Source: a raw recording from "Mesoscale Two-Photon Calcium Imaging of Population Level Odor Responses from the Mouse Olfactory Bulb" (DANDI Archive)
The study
The authors image the glomerular layer of the dorsal olfactory bulb in awake, head-fixed mice on a running wheel, and ask how odours are represented across the glomeruli, during an odour and after it ends.

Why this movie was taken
It is one of many presentations, not chosen for what it shows. In this protocol four odours were each given 10 times for 5 s, in blocks. Here a male Thy1-GCaMP6f mouse gets methyl salicylate (presentation 8) from 9.8 to 14.8 s. GCaMP6f brightens as calcium rises. Top panel: fluorescence. Bottom panel: change (dF/F) from the mean before the odour; dark grey is none, white a rise (to +112%), black a fall (to -34%), with dim pixels damped. Two-photon mesoscope; three stitched strips; 5 µm per pixel, each panel about 1.5 mm wide. 152 frames over 59.42 s, about 0.39 s apart, each averaging 7 raw frames, so faster changes are blurred. No motion or bleaching correction: tissue shifts can look like rises or falls. Wheel speed (unit unknown) was 4.4 to 11.6 per 3 s bin from 9 to 21 s, 1.9 in the first bin, otherwise near zero. The picture may be rotated or mirrored.

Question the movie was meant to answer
Does glomerular fluorescence change around the odour, and if so where, when and in which direction?

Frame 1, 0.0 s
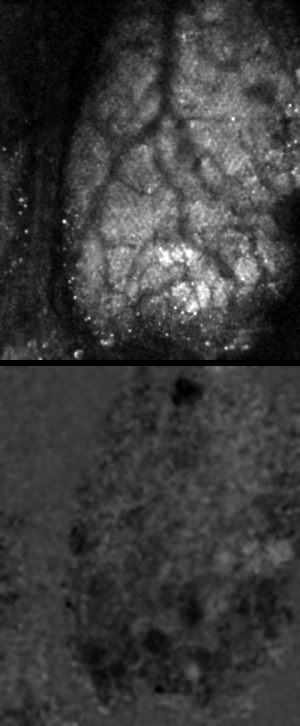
This is the input stage of the dorsal olfactory bulb. Each glomerulus collects axons from olfactory sensory neurons that express one receptor type, and passes their glutamate signal to the dendritic tufts of mitral and tufted cells. Local interneurons shape that transfer through inhibition. In Thy1-GCaMP6f mice the indicator is known to be strong in mitral and tufted cell bodies and dendrites (PMC8127944), so the signal here should largely report calcium in the tufts of the bulb's output neurons, rather than in the sensory axons. Methyl salicylate, due at 9.8 s, will test which glomeruli are excited or suppressed, and whether any change outlasts the odour.

For now the bulb is in its spontaneous state, driven by breathing, background odours and ongoing circuit activity. Tufts packed between branching, dark surface vessels glow unevenly, brightest in a cluster near one end of the bulb; resting calcium, indicator level and focal depth could all contribute. Several glomerulus-sized patches, around that cluster and at the opposite end, sit below their own pre-odour mean, while a few are slightly above it. Different glomeruli therefore probably carry separate ongoing activity, although slight tissue movement, with some wheel motion in this first bin, could mimic part of it.

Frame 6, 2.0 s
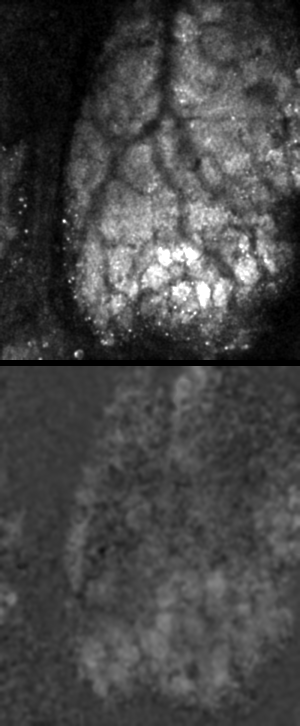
Before any odour, the tufts fluctuate together and individually from one frame to the next, with no lasting change. The glomeruli that began below their mean had recovered by 0.4 s. A broad dip of about 12% followed at 1.2 s, deepest in several glomeruli around the bright cluster while close neighbours stayed slightly above baseline. By 2.0 s the whole bulb is about 10% above its mean, most clearly at the cluster end. These swings reverse within about 0.4 to 0.8 s.

The shared part is probably sniff-driven input. In other awake mice each sniff produces a small response in all glomeruli even without odour, and the average signal of the whole bulb serves as a proxy for breathing (PMC3610170). Awake mice usually breathe at several hertz, so these averaged frames would blur single breaths and cannot follow their rhythm. Opposite changes in neighbouring glomeruli suggest partly independent input or local inhibition. The vessels shift sideways by no more than about 1 µm, so sideways movement explains little of this, though a change in focal depth is not excluded. An odour response must therefore outlast this flicker or clearly exceed it.

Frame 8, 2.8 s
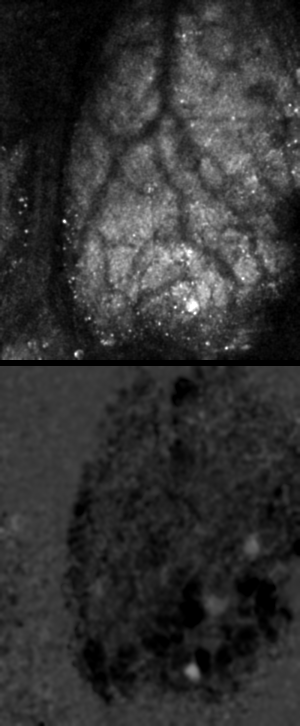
Before any odour, most mitral and tufted cell tufts abruptly lose calcium while a few gain it. The bulb is still about 8% above its mean at 2.4 s. By 2.8 s it has dropped to about 16% below, most deeply in the bright cluster and nearby glomeruli, several of which lose 30 to 40%. Three separate glomeruli stay up or rise instead, most strongly one at the cluster's edge, which already brightens at 2.4 s.

The vessels move by less than about 1 µm and small bright puncta outside the bulb lose only about 5% of their brightness, and rises sit beside falls with glomerulus-sized borders, so a sideways shift or a general loss of light is an unlikely cause; a change in focal depth could still contribute. Such fast dimming fits GCaMP6f decay after firing drops, probably because a breathing pause or slower sniff removed airflow-driven input. The rising glomeruli may be released from inhibition or receive different input; breathing is not shown.

This suggests that a good part of the cluster's earlier brightness was ongoing activity rather than just indicator level. Suppression alone therefore cannot be taken as an odour response.

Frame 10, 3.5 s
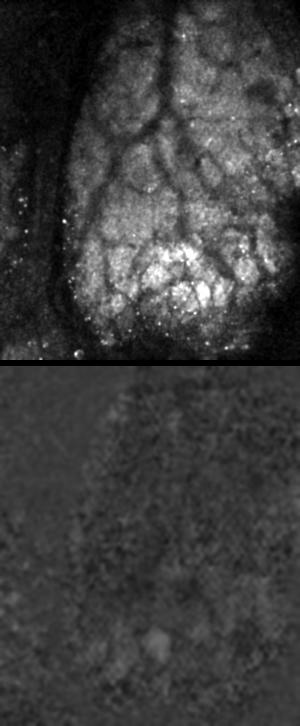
The mitral and tufted cell tufts regain their resting calcium, so the dip was a brief pause in ongoing activity. Most of the bulb is only slightly below baseline by 3.1 s and back at it by 3.5 s, with the cluster's individual glomeruli bright and sharply outlined again. The three glomeruli that rose during the dip lose their gain by 3.1 s, including the strong one at the cluster's edge, just as its suppressed neighbour brightens.

This reciprocal return fits airflow-driven input resuming and restoring inhibition onto those three, but a focal-depth change that reversed would look similar. The dip fell within the first bin, when the wheel was moving, and recovery came near its end, so movement or altered breathing remains possible.

One glomerulus in the cluster stays apart: its modest rise starts around 3.1 s and is clearer at 3.5 s, probably from its own spontaneous input, since no odour has been given.

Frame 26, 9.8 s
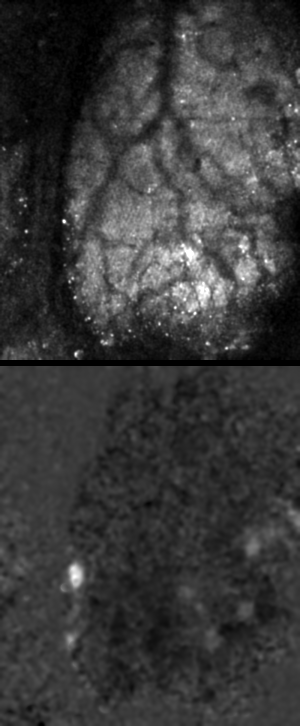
The tufts keep flickering until the first odour-driven glomeruli light up at 9.8 s. Until 7.9 s mitral and tufted cells show only brief swings, and the cluster glomerulus that stood apart at 3.5 s has lost its rise by 4.7 s. Calcium then dips by 6 to 8% across the bulb at 8.3 to 8.7 s, returns to about 6% above the mean at 9.1 to 9.4 s, and dips again by about 9% at 9.8 s, with the cluster visibly dimmer. The first of these dips precedes the odour and both are as brief as earlier ones, so altered breathing, perhaps linked to the start of running, is likelier than methyl salicylate; a focal shift could contribute.

Against the 9.8 s dip one small spot on the bulb's margin nearly doubles its brightness, far beyond the earlier flicker, with a weaker one further along that margin and modest rises in a few glomeruli in the cluster and on the opposite side. These could be the first excitation by odour, but this frame falls right at nominal onset. A running-related shift could also produce rises along the margin, though the vessels move by only about 1 µm. Persistence through the odour would favour a true response.

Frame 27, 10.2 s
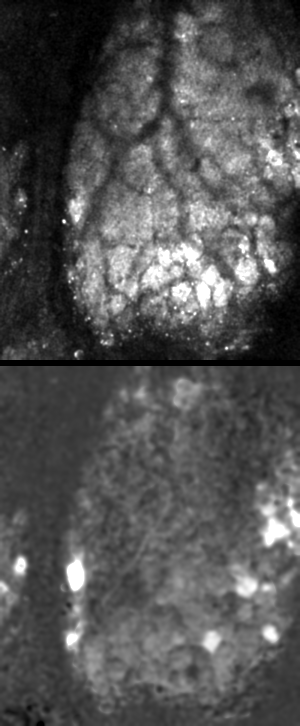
Methyl salicylate now appears to drive a sparse set of glomeruli strongly. Mitral and tufted cell tufts gain calcium within one 0.4 s frame in several compact, glomerulus-sized patches: both marginal spots seen at 9.8 s, a group at the opposite margin, single glomeruli in and around the bright cluster, and one patch across the dark gap, probably in the other bulb. The larger marginal spot reaches about four times its resting brightness, beyond the top of the change scale, and most of the others about double or more. Close neighbours change far less, as expected if only some receptor types bind the odour and local inhibition limits spread.

The vessels have moved by only about 1 to 2 µm, so a running-related shift now looks less likely to explain these rises. Of the modest risers at 9.8 s, one in the cluster grows sharply, while one near the opposite margin merely keeps its level and no longer stands out.

The rest of the bulb also swings from about 9% below its mean to about 22% above it, a gain larger than any earlier fluctuation. It could reflect renewed sniffing, diffuse odour drive or a focal change, and is not clearly odour-specific.

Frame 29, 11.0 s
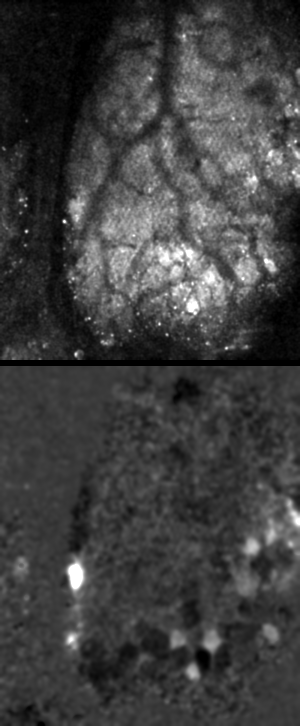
Methyl salicylate's response is turning from a fast burst of excitation into a mixed pattern of excited and suppressed glomeruli. All the strong responders sag together: the larger marginal spot falls from about +315% to +200%, though it stays off the top of the change scale, and the opposite-margin group and the patch across the gap lose more than half of their gain. Adapting sensory input, growing inhibition or a weaker sniff could do this. The cluster riser from 10.2 s stays clearly raised, and a neighbour that had begun to rise then holds too. Another cluster glomerulus rises only at 10.6 s, and the one near the opposite margin that was modest at 9.8 s climbs to about +80%; weaker or slower receptor input could delay them.

One glomerulus wedged between cluster risers falls at 10.6 s, while most of the bulb is still about 20% raised, and deepens to about 30% below baseline by 11.0 s. Lateral inhibition through local interneurons could explain this selective loss. The wider cluster dimming at 11.0 s is less certain: the broad gain vanishes with it, and it resembles the dip at 2.8 s, so altered breathing or focus could contribute.

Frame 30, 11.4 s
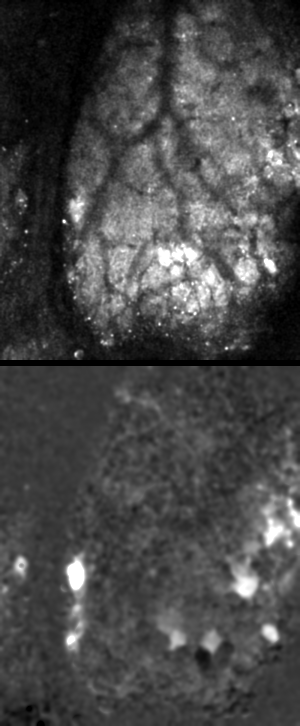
Methyl salicylate excites many of the same tufts again, so the sag at 11.0 s was not lasting adaptation. The opposite-margin group and the patch across the gap brighten together, two glomeruli between that group and the cluster climb from modest to strong, and the larger marginal spot returns to about four times its resting brightness. A shared cause is likely, probably fresh odour drawn in by a stronger or renewed sniff, though breathing is not shown.

Most of the wider cluster dimming disappears in the same frame, which fits a brief breathing or focus effect better than sustained odour inhibition. The wedged glomerulus remains clearly suppressed, at about 24% below baseline, and a neighbour stays weakly low, so local lateral inhibition remains plausible there.

Responses do not all move together. The cluster riser from 10.2 s and the neighbour that rose with it hold, but the cluster glomerulus that joined at 10.6 s drops from about +60% to +18%, and the glomerulus beside the opposite-margin group weakens. These glomeruli probably differ in receptor input or inhibition, making the odour pattern change over time.

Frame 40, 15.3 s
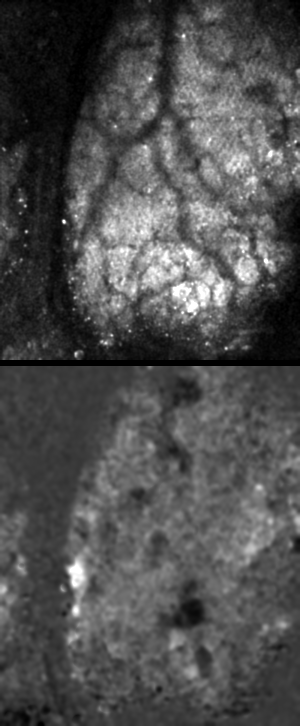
Methyl salicylate holds its glomerular pattern until the odour ends, then most of the excitation collapses. From 11.4 to 15.0 s, tufts in the larger marginal spot (about +300 to +340%), the opposite-margin group and nearby glomeruli stay strongly excited, so their input adapts little. The cluster riser from 10.2 s weakens slightly, while the cluster glomerulus that dropped at 11.4 s is excited again. The wedged glomerulus stays 20 to 30% below baseline, which strengthens the case for local inhibition.

By 15.3 s, about 0.5 s after odour-off, the glomeruli between the opposite margin and the cluster are no brighter than the rest of the bulb, and the marginal and opposite-margin responders have lost more than half of their gain, fast enough for GCaMP6f decay once receptor drive stops. The larger marginal spot still holds about +110%, and the wedged glomerulus remains low. Several glomeruli not suppressed before now fall, deepest among the brightest cluster tufts; this could be off-inhibition or lost ongoing drive. The bulb moves by less than 1 µm in this step and small puncta keep their brightness, so a focal shift is an unlikely cause of the collapse.

The broad gain returns from 12.6 s at about 13 to 20% and outlasts the odour, so altered breathing or running state fits it better than odour drive.

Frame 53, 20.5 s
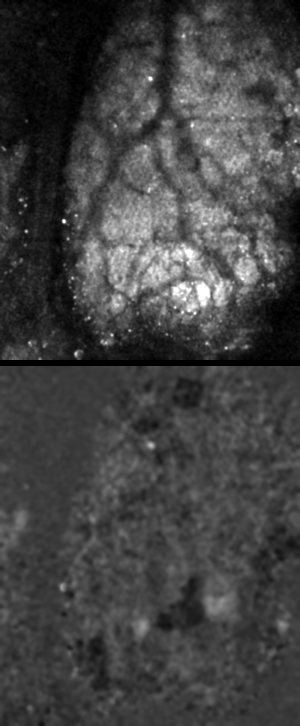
The bulb finishes its odour response, then returns to spontaneous activity. The larger marginal spot loses most of its remaining gain by 15.7 s and matches the bulb by 16.5 s. A smaller marginal spot, the late riser near the opposite margin and one or two cluster glomeruli fade more slowly, to about 17 s, so excitation outlasts methyl salicylate by about one to two seconds. The wedged glomerulus recovers by 15.7 s, which fits local inhibition fading once odour drive stops.

The cluster tufts that fell at 15.3 s stay low through 16.9 s and are back by 18.1 s. At 19.7 s many of the same tufts dim again; the glomerulus beside them brightens at 20.1 s, and the dip spreads at 20.5 s. This recurrence without odour resembles the 2.8 s dip, with similar neighbouring rises, so off-inhibition alone is a less convincing account of the 15.3 s falls. A glomerulus at the end far from the cluster is also low at 15.7 s and deeply so at 19.7 to 20.1 s while the bulb around it is raised. Variable airflow drive with reciprocal inhibition, or focal shifts, could explain these.

The broad gain, about 15 to 23%, persists to 19.7 s and is down to 5% by 20.5 s, near the end of running. That supports a state or breathing effect, but at the cluster end the gain halves abruptly along a straight line, probably a strip seam, which points to some imaging contribution.

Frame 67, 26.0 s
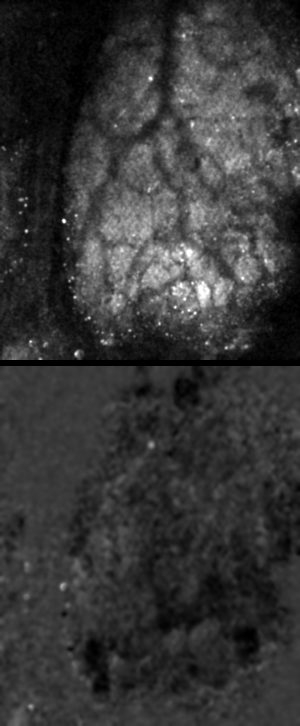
With the odour gone and running over, mitral and tufted cells briefly light part of the odour pattern again, then settle into patchy, lower activity. At 20.9 s, six seconds after odour-off, the bulb rebounds to about 11% above baseline, and the larger marginal spot, part of the opposite-margin group and a glomerulus between that group and the cluster rise by roughly 35 to 55%. It is gone by 21.2 s. A strong sniff drawing in residual odour would explain it, although other glomeruli rise too and breathing is not shown. The cluster dip of 20.5 s has also faded by 21.2 s, along with most of its neighbour's rise.

The broad gain is lost by 22.0 s. The bulb then stays within about 5% of baseline until it sags to about 10% below at 26.0 s. The far-end glomerulus is low in every frame from 21.6 s. Another beside the cluster is weakly low at 22.4 s and deep from 24.4 s, joined at 26.0 s by a patch near the opposite margin. Such selective, seconds-long losses outlast the 0.4 to 0.8 s swings seen before the odour. They probably reflect weaker airflow-driven input or local inhibition in a quieter state. Delayed odour suppression seems less likely, because these falls deepen about 10 s after odour-off. One cluster glomerulus that the odour had excited instead stays about 15 to 28% raised until 23.6 s.

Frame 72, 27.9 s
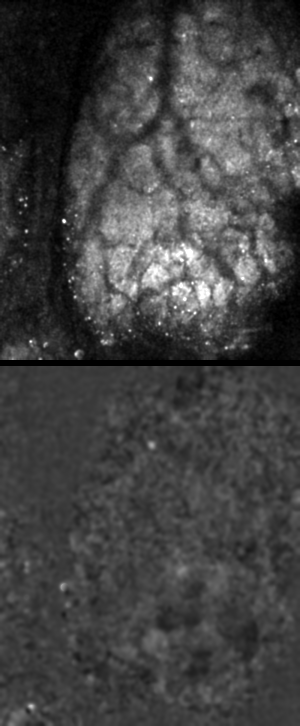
Mitral and tufted cells leave the broad low state in fits and starts, with no odour present for over 11 s. The bulb lifts close to baseline at 26.8 s, sags partly at 27.2 to 27.5 s, and lifts again by 27.9 s. The glomerulus at the far end and the low one beside the cluster, on the side away from the other bulb, both follow this course, shallow when the bulb lifts and deep when it sags. A shared drive such as sniff-driven input could link them, but glomerular outlines also look crisper at 27.9 s, so focus may contribute.

The deep patch on the side facing the other bulb mostly recovers by 26.4 s, so my "seconds-long" loss was too strong there, and the far-end loss is intermittent rather than steady.

Local differences persist. Adjoining glomeruli at the cluster's edge stay low from 27.2 to 27.9 s, and the brightest cluster tuft dims at 27.9 s while a close neighbour rises, probably from separate input or inhibition.

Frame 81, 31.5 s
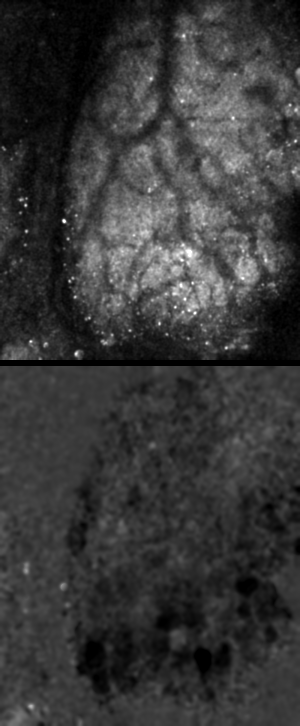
Mitral and tufted cells sag again without odour, and this time a selective, steep loss of calcium follows. The bulb is near baseline at 28.3 s and dips mildly, by about 5%, at 28.7 to 29.1 s. The adjoining glomeruli at the cluster's edge then deepen at 30.3 to 30.7 s while most of the bulb stays close to baseline. By 31.5 s several sharply bounded glomeruli in the cluster, on the side facing the other bulb and on the opposite side fall steeply, and the bright cluster tufts fade.

The mouse is nearly still, so running is an unlikely cause. Weaker sniff-driven input would probably hit the most spontaneously active glomeruli hardest, with local inhibition adding to it; one cluster glomerulus that methyl salicylate had excited stays at or slightly above baseline among suppressed neighbours. The vessels shift by less than 1 µm and puncta remain sharp, so sideways movement cannot explain these losses, though a small change in focal depth is not excluded.

The far-end glomerulus is low at 30.7 s yet shallow at 31.5 s, which weakens the shared drive I proposed for it.

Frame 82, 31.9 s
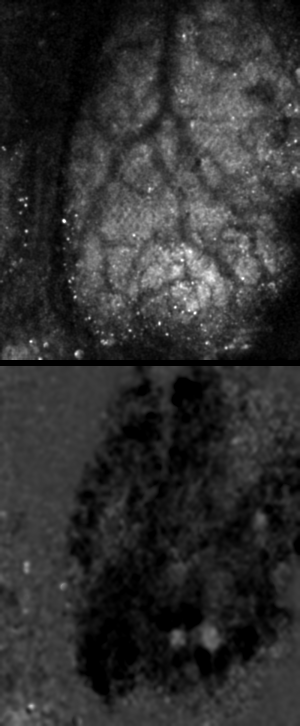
Mitral and tufted cells now lose calcium across most of the bulb within one 0.4 s frame, the broadest and deepest fall so far, with no odour for 17 s and the mouse nearly still. The steep losses at 31.5 s therefore look like the leading edge of this wider event; those glomeruli stay low while the far end and middle join them.

The loss is not uniform. The slightly raised cluster glomerulus brightens further, a second beside it rises sharply against deeply suppressed neighbours, and a weaker riser appears near the opposite margin. Much of that side's far flank stays near baseline.

This repeats the 2.8 s pattern more strongly. A breathing pause removing airflow-driven input, with a few glomeruli released from inhibition, would fit, though breathing is not shown. Vessels stay in place, arguing against a large sideways shift, but a tilt or focus change could produce a broad fall that spares one flank.

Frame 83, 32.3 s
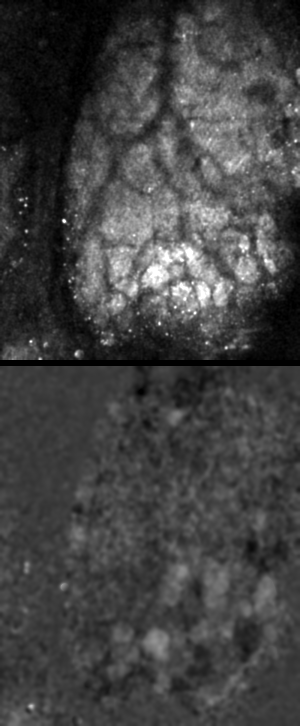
Mitral and tufted cell tufts regain calcium across nearly the whole bulb within one 0.4 s frame, so the deep loss was a brief interruption of ongoing activity. No odour is present. The simplest account is that airflow-driven input resumed after a pause, because GCaMP6f rises fast enough to follow renewed firing.

The recovery reverses the local pattern only in part. Of the two cluster glomeruli that rose during the dip, one loses much of its gain and the other keeps about 17%, while a formerly suppressed glomerulus beside it overshoots to about 44% above baseline. This weakly resembles the exchange at 3.5 s. Returning inhibition onto one riser is possible, with rebound or stronger input in the overshooting neighbour. Several glomeruli between the cluster and the bulb's middle, and one near the opposite margin, also overshoot, whereas a few beside the cluster and at the far end remain low.

Glomerular borders sharpen as the bulb brightens and a thin bright rim appears along its margin, so returning focus may add to the recovery, although the bulb shifts sideways by less than 1 µm.

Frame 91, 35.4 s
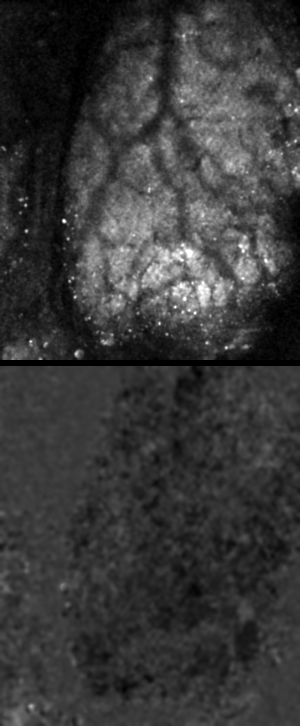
Mitral and tufted cells lose the rebound quickly, then slip into a milder, more even low state, with no odour for about 20 s. Most overshooting glomeruli are near baseline by 32.7 s, and the strongest, in the cluster, follows by 33.4 s, so the overshoot was a brief surge rather than a lasting reset.

Two of those glomeruli then rise again at different moments: one between cluster and middle peaks at 33.8 s and is fading at 34.2 s, when the cluster overshooter brightens. This staggered return suggests separate spontaneous inputs or local inhibition, and a uniform focal shift would not easily produce it.

By 35.0 to 35.4 s the bulb sags broadly and the cluster dims. A glomerulus beside the cluster, on the side away from the other bulb, is low again as at 32.3 s, after staying close to baseline in between, while its small neighbour is slightly raised. That recurring pairing fits local inhibition; weaker airflow-driven input, or a small focus change, could explain the broad sag.

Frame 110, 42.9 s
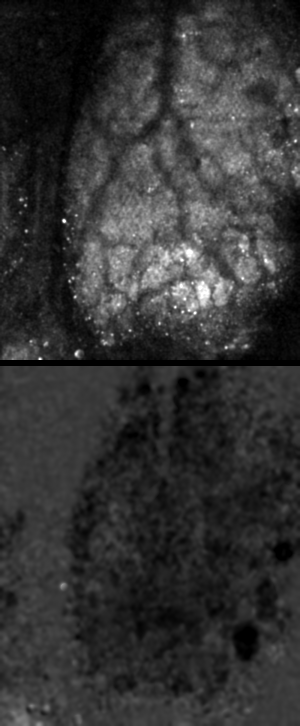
The bulb stays in its quiet, fluctuating state 20 to 28 s after odour-off. The sag of 35.4 s holds at about 7 to 10% below baseline for more than three seconds, longer than earlier shared dips, gives way to a patchy lift near 39.4 s and ends in another selective loss. The suppressed glomerulus beside the cluster is less low at 36.6 s but falls again at 37.4 s. Meanwhile the bright cluster tuft that methyl salicylate had suppressed dims to about 33% below baseline at 37.0 s and is still low at 37.8 s, without any odour, so that glomerulus also loses calcium spontaneously. At 39.4 s tufts between cluster and middle gain modestly while flanking regions stay low; at 40.5 s one small glomerulus stands out, and it has faded by 41.7 s, before two adjoining glomeruli rise at 42.1 s. Patchy spontaneous input is likely.

By 42.9 s the bulb sags to about 16% below baseline, and the glomerulus beside the cluster loses calcium far more deeply than at 35.4 s, joined by two glomeruli nearer the margin away from the other bulb. Their sharp borders suggest lost ongoing drive or local inhibition; the vessels do not shift measurably. The small neighbour is not clearly raised this time, which weakens the reciprocal pairing I proposed.

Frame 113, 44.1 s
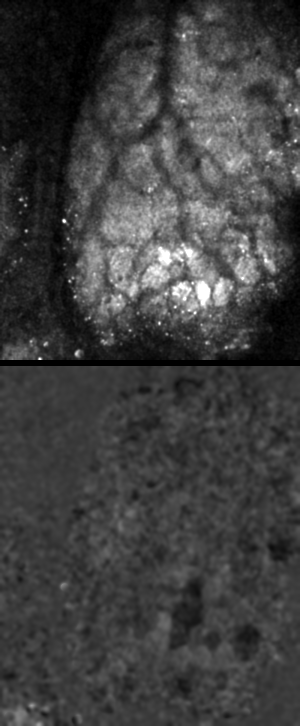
Mitral and tufted cells regain calcium across most of the bulb, but one part of the cluster then drops out. The broad sag lifts by 43.3 s, first and most clearly at the cluster end, pauses at 43.7 s and reaches about baseline by 44.1 s. As before, renewed sniff-driven input or returning focus could explain this shared recovery, with no odour for 29 s.

At 44.1 s, a sharply bounded group of adjoining cluster tufts falls within one 0.4 s frame while the rest of the bulb rises. The tuft directly beside it is modestly raised and stands out brighter. Opposite changes across a shared border are hard to get from a general focus change; local inhibition or separate loss and gain of receptor input is more likely, but one frame cannot show whether the loss lasts.

The glomerulus beside the cluster stays low throughout, though less deeply than at 42.9 s. It therefore outlasts the broad sag, which supports a loss of its own drive or sustained local inhibition.

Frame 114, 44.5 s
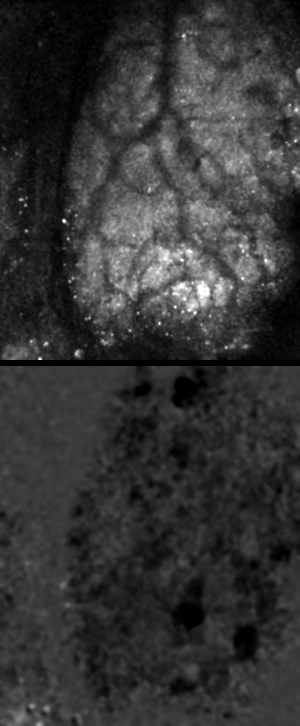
Mitral and tufted cells sag across the bulb again within one 0.4 s frame, so the recovery at 44.1 s was brief, and a few glomeruli lose far more calcium than the rest. In the cluster group that dropped out, one round glomerulus deepens sharply, its neighbour toward the bulb's middle stays moderately low, and the part on the other side returns close to its surroundings. I treated that group as one unit, but its members now separate, which suggests independent inputs or inhibition.

The glomerulus beside the cluster also deepens, and one at the far end falls steeply from near baseline, with a smaller companion. A shared loss of sniff-driven input could hit these distant sites together, with no odour for about 30 s.

The raised tuft beside the group loses its gain, so the opposite change did not last and gives little support for sustained reciprocal inhibition. Puncta and vessels stay in place, arguing against a large shift; a small focus change could still add to the broad sag.

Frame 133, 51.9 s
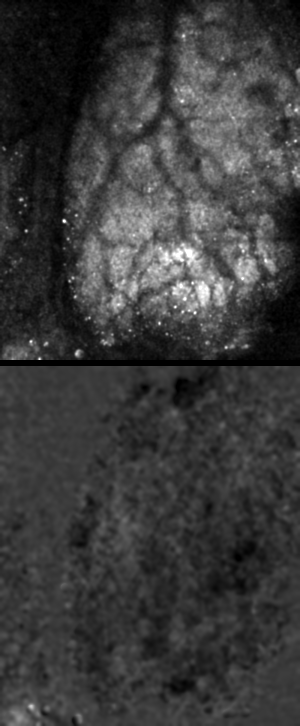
Mitral and tufted cells lose a little more calcium, to about 19% below baseline at 44.9 s, then recover and keep swinging around a low level, with no odour for up to 37 s. By 45.6 s the deeply suppressed cluster glomerulus is slightly above baseline and the one beside the cluster has nearly recovered. Losses this brief fit a pause in ongoing drive better than lasting inhibition. The bulb then swings every second or so between about 3% and 16% below baseline: low at 46.8, 48.8 and 51.2 s, lifting at 48.0, 49.2 and 50.4 s, and at about 6% below by 51.9 s. Varying sniff-driven input probably causes this, with some focal drift.

The far-end glomerulus is shallow at 45.6 s but then stays lower than the rest even when the bulb lifts, and is still low at 51.9 s. This weakens the shared loss I proposed at 44.5 s. In the cluster, a small glomerulus that methyl salicylate had excited stays near baseline through most of these sags and rises to about 30% above it at 49.2 and 50.4 s, suggesting separate input. One glomerulus is not the odour pattern, and nothing here resembles a delayed methyl salicylate response.

